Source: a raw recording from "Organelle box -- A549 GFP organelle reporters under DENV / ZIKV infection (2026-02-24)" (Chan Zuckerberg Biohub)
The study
Live A549 human lung adenocarcinoma cells, each well carrying one GFP-tagged organelle marker, were imaged in 3D every 6 h on a spinning-disk confocal in two uninfected wells, a Dengue-virus well and a Zika-virus well.

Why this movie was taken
It is one of 9 Dengue fields (well C2) with this marker, part of a systematic collection across organelles and infection conditions; it was not chosen for what it shows and may be uneventful. Left panel: GFP-tagged TOMM70, a mitochondrial outer membrane marker, as a maximum projection that may not span the full cell depth (gamma 0.7, fixed contrast; brightest parts can saturate). Right panel: label-free phase of the same field, one plane. Scale 0.352 µm per pixel. Four frames, at 0, 6, 12 and 18 h after the first frame; filming began a few hours after virus was added, exact delay and dose not given. No channel reports which cells are infected. Cells can move, divide or detach unseen between frames. Bleaching, drift and focus are uncorrected, and fields of one well may overlap and are not independent replicates.

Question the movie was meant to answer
Do the distribution, shape or brightness of the mitochondrial marker, and the cells' appearance in phase, change over 18 h in a Dengue-exposed well, and if so how does this compare with uninfected and Zika wells?

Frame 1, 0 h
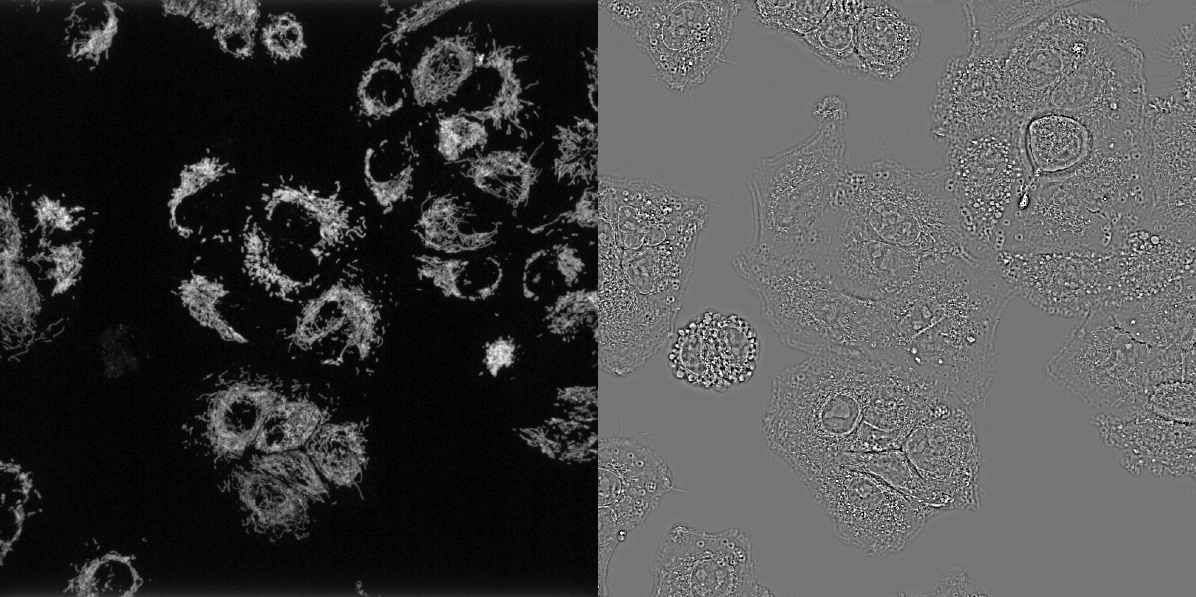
These A549 lung epithelial cells grow as flat islands, each powered by mitochondria that continually fuse, divide and travel along microtubules. TOMM70 sits in the mitochondrial outer membrane, where it receives chaperone-delivered precursor proteins for import. In other work it also links MAVS, the antiviral signalling adaptor, to downstream kinases through Hsp90 [PMC12667937]. Dengue replicates on remodelled ER membranes, and published studies report both elongation, through impaired DRP1-driven fission [reviewed in PMC7785723], and fragmentation with blocked fusion, through mitofusin cleavage, the latter in A549 cells [PMC4696832]. The experiment asks whether either shift, or cell damage, emerges over 18 h.

A few hours after exposure, most cells are spread, with mitochondria gathered around dark nuclei and thinning toward the edges. Their networks already differ: the compact island below centre, with about five separate networks, holds long, interwoven filaments, whereas two adjoining nuclei in the central sheet, in two cells or one binucleate cell, are bordered by two arcs of mostly short rods. One flat cell toward the right keeps its mitochondria in a bright clump beside its nucleus. An isolated, rounded body packed with refractile granules contains two smoothly outlined nuclei, so it is probably a pair of cells, or one binucleate cell, with little tagged TOMM70; nothing shows that it is dying. Another round, refractile cell with a dense TOMM70 network sits on or among its neighbours. With no infection reporter, this variety is a baseline, not evidence of Dengue's effect.

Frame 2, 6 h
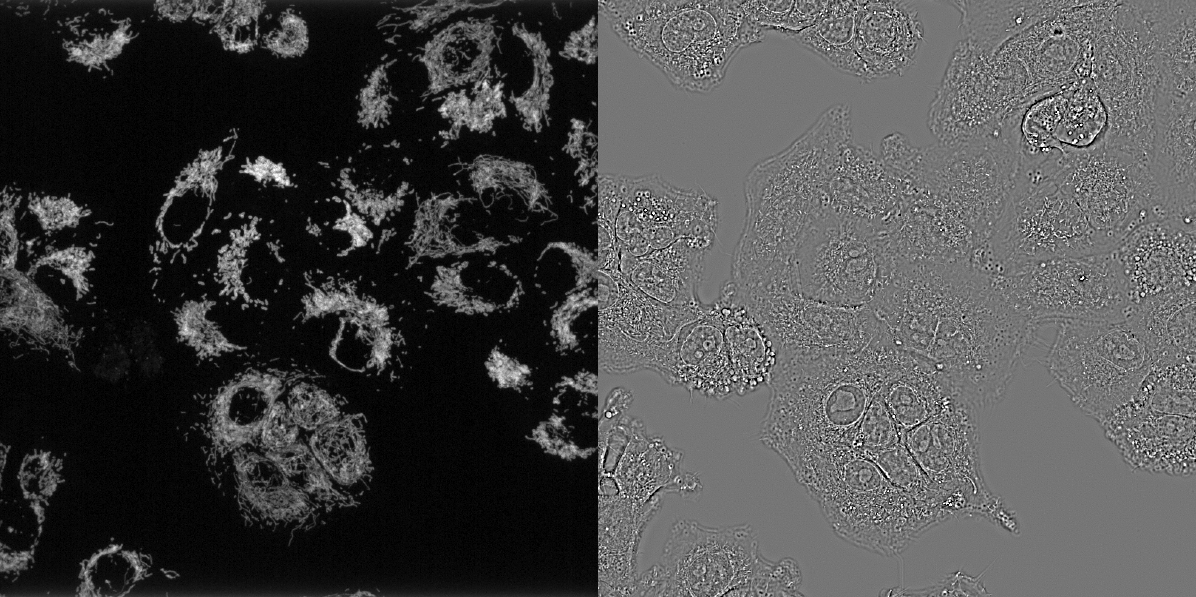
The cells are moving and reorganising their mitochondria, but they show no uniform response. The compact island keeps its interwoven filaments and now has about six separate mitochondrial networks where there were five, probably through an unseen division, so at least some cells appear to be proliferating.

In the central sheet, the two nuclei that lay side by side have parted, favouring two cells over one binucleate cell. One keeps a one-sided arc of short, stubby rods, while two compact, bright TOMM70 clusters now lie nearby. Motors gathering mitochondria along microtubules could pack such clusters, as could cell movement and changes in cell height; fission alone would shorten mitochondria without gathering them. A neighbour just to the right keeps long filaments, so short mitochondria are not field-wide; differing infection status could explain that, but so could ordinary cell variation.

The granule-packed body has flattened against the left island as two adjoining cells, each with a clear nucleus and its own faint TOMM70 network. They look viable, so their dimness more likely means low expression of the tagged protein than loss of mitochondria. The round cell at upper right is still refractile but now two-lobed, with a notch in its TOMM70 network, so it may be dividing or may already be two cells. No widespread cell damage is evident.

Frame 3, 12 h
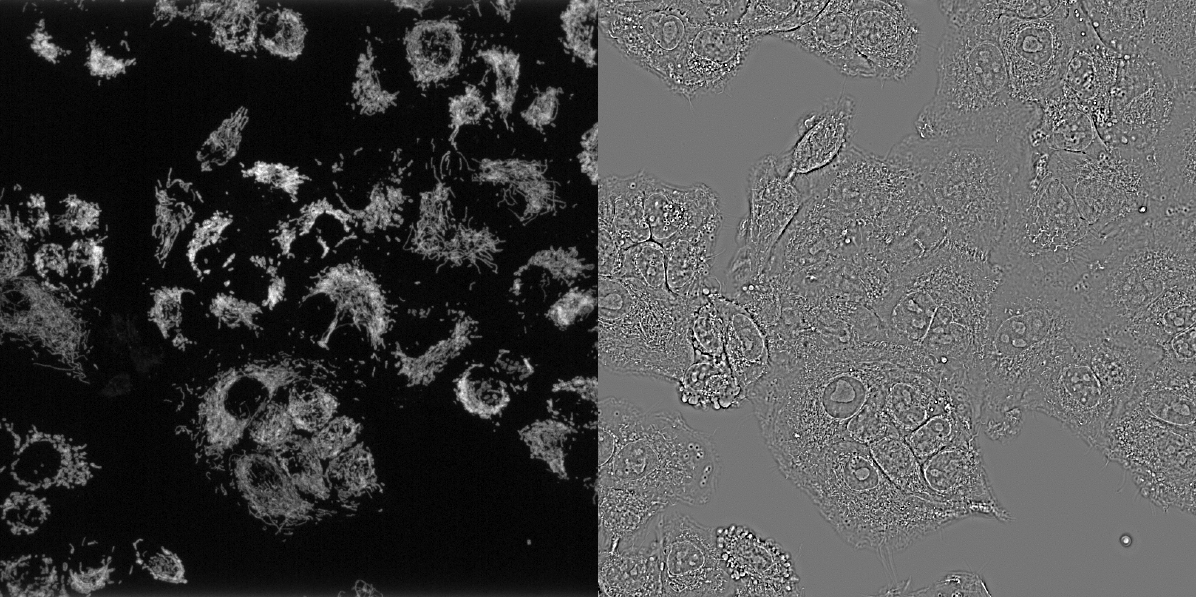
The cells are still dividing and remodelling their mitochondria, with no field-wide shift toward fragmentation or elongation. Where one broad cell with a single elongated network bordered the central sheet, two narrow, raised cells now sit, each with its own filaments and still joined by a thin bridge. They are probably daughters late in separation, with the mitochondria shared between them, although the division itself fell between frames. The compact island has reached about seven networks. The refractile, two-lobed cell at upper right is gone, replaced by flatter, nucleated cells with small networks, so it evidently survived and probably divided.

One of the two compact TOMM70 clusters in the sheet has apparently opened into an arc around a nuclear region, while the other persists. Toward the right, where one bright clump lay, a ring of mitochondria now surrounds a nucleus beside a smaller network. Some clustering thus looks reversible, as expected from transport, cell-shape change or division, and need not signal damage. Short rods and neighbouring long filaments still coexist.

Beside the left island, three separate faint networks now replace two: two elongated cells with clear nuclei and a rounder, granule-packed one at the free edge. One of the dim cells has probably divided, so low TOMM70 signal and refractile granules go with continued growth here. A second granule-packed cell near the bottom retains clear TOMM70, so granularity and low signal are separable. Neither identifies infection.

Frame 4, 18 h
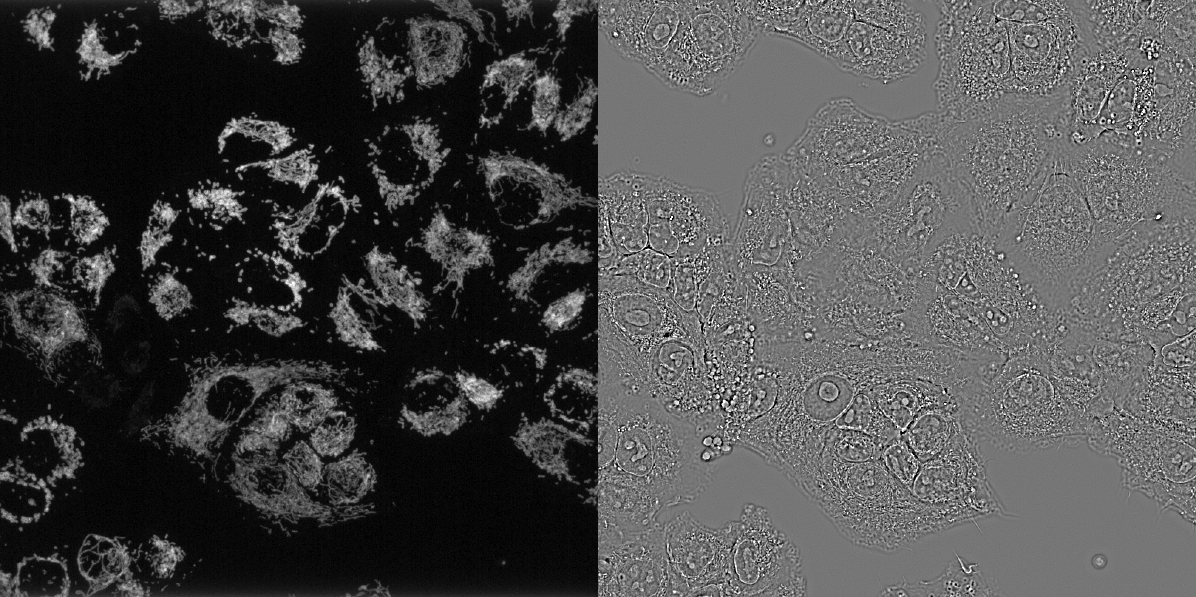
The cells keep repositioning their mitochondria, and morphology still differs from cell to cell, with no shared shift by 18 h. In the central sheet, one cell now carries rounded, bead-like mitochondria in a broken arc around its nuclear region, suggesting local fission or swelling, while an adjacent cell wraps its nucleus in connected filaments. The island below, now with about eight nuclei, retains its interwoven networks, so fragmentation remains restricted. Its largest nucleus has exchanged an irregular nucleolus for a compact sphere, which could reflect altered ribosomal RNA synthesis, though nothing here reports that.

The narrow cell at the sheet's upper left edge is no longer distinct; a broad, flat margin occupies that area, with two networks behind it, consistent with the raised cells spreading again.

The granule-packed cell near the bottom has apparently flattened and kept its TOMM70, so that state can be reversible. Beside the left island, the dim cells have spread apart and four faint networks can be separated, at least one beside an intact nucleus. Two cells have thus probably become four, which argues against their death, although granules obscure several nuclei. A few round bodies at the free edge may have been shed by them or be debris. This field alone shows no clear Dengue effect; attributing any single cell's state to virus needs an infection label.

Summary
A549 cells keep their mitochondria as a network balanced between fusion and fission and positioned around the nucleus by the cytoskeleton; TOMM70 marks its outer membrane. At 0 h, cells already differed: the compact island below centre held long filaments, while arcs of short, thick rods bordered two central nuclei. By 6 h, those nuclei had parted and compact TOMM70 clusters had appeared in the sheet. At 12 h, one cluster had apparently opened into an arc, and two narrow cells joined by a thin bridge, probably fresh daughters, bordered the sheet. By 18 h, cells had spread into some of the gaps, and bead-like mitochondria lay around at least one nuclear region, while neighbours and the island kept filaments. Growth is the steadiest trend: the island's networks rose from about five to eight, and a dim, granule-packed pair probably became three, then four cells. Cell-covered area rose from about 65% to 82% of the field, though no division was caught in the act. These changes fit proliferation, spreading and local mitochondrial remodelling, without a common trajectory.

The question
Mitochondrial distribution and shape change in individual cells: compact clusters appear at 6 h, one apparently opens by 12 h, and beads are clear at 18 h. Field-wide, mean TOMM70 brightness per mitochondrial area falls by only about 5%, and the share of mitochondrial area in long objects drifts from about 0.28 to 0.23. A similar drift occurs in one uninfected field (0.32 to 0.27) and a Zika field (0.31 to 0.23), while another uninfected field falls only slightly (0.31 to 0.29) and a second Dengue field does not fall. Mitochondrial area and cell cover rise in all five fields compared. These measures show no Dengue-specific change, but dense networks merge in projection, and one or two fields per condition could hide a modest effect or one confined to few infected cells. Granule-packed, rounded cells and very dim TOMM70 cells also occur in an uninfected field. In phase, cells spread and become more crowded, with no clear cell death. Attribution of any one cell's state to Dengue still needs an infection label.

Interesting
1. Beaded mitochondria occur beside filamentous neighbours at 18 h, with a similar beaded ring in a lower-left cell. This could reflect infection, local stress or normal variation. The contrast is clear; its cause is unknown. Viral NS3 or dsRNA staining with a membrane-potential dye would test it.

2. Small cells form a tight nest, increasingly bordered by a larger cell's long filaments from 6 to 18 h. This could be clonal crowding beneath or beside a spread cell, or, less likely, cell-in-cell enclosure. Confidence in enclosure is low; 3D membrane imaging and minute-scale tracking would distinguish these.

3. The dim body contains two nuclei at 0 h, becomes two cells, then shows three faint networks at 12 h and four at 18 h, with no evident loss of its total faint signal. The likeliest reading is one clone that inherited low tag expression and keeps dividing; lost mitochondria are less likely in cells that still grow. An independent mitochondrial stain, a total TOMM70 antibody and lineage tracking would tell.

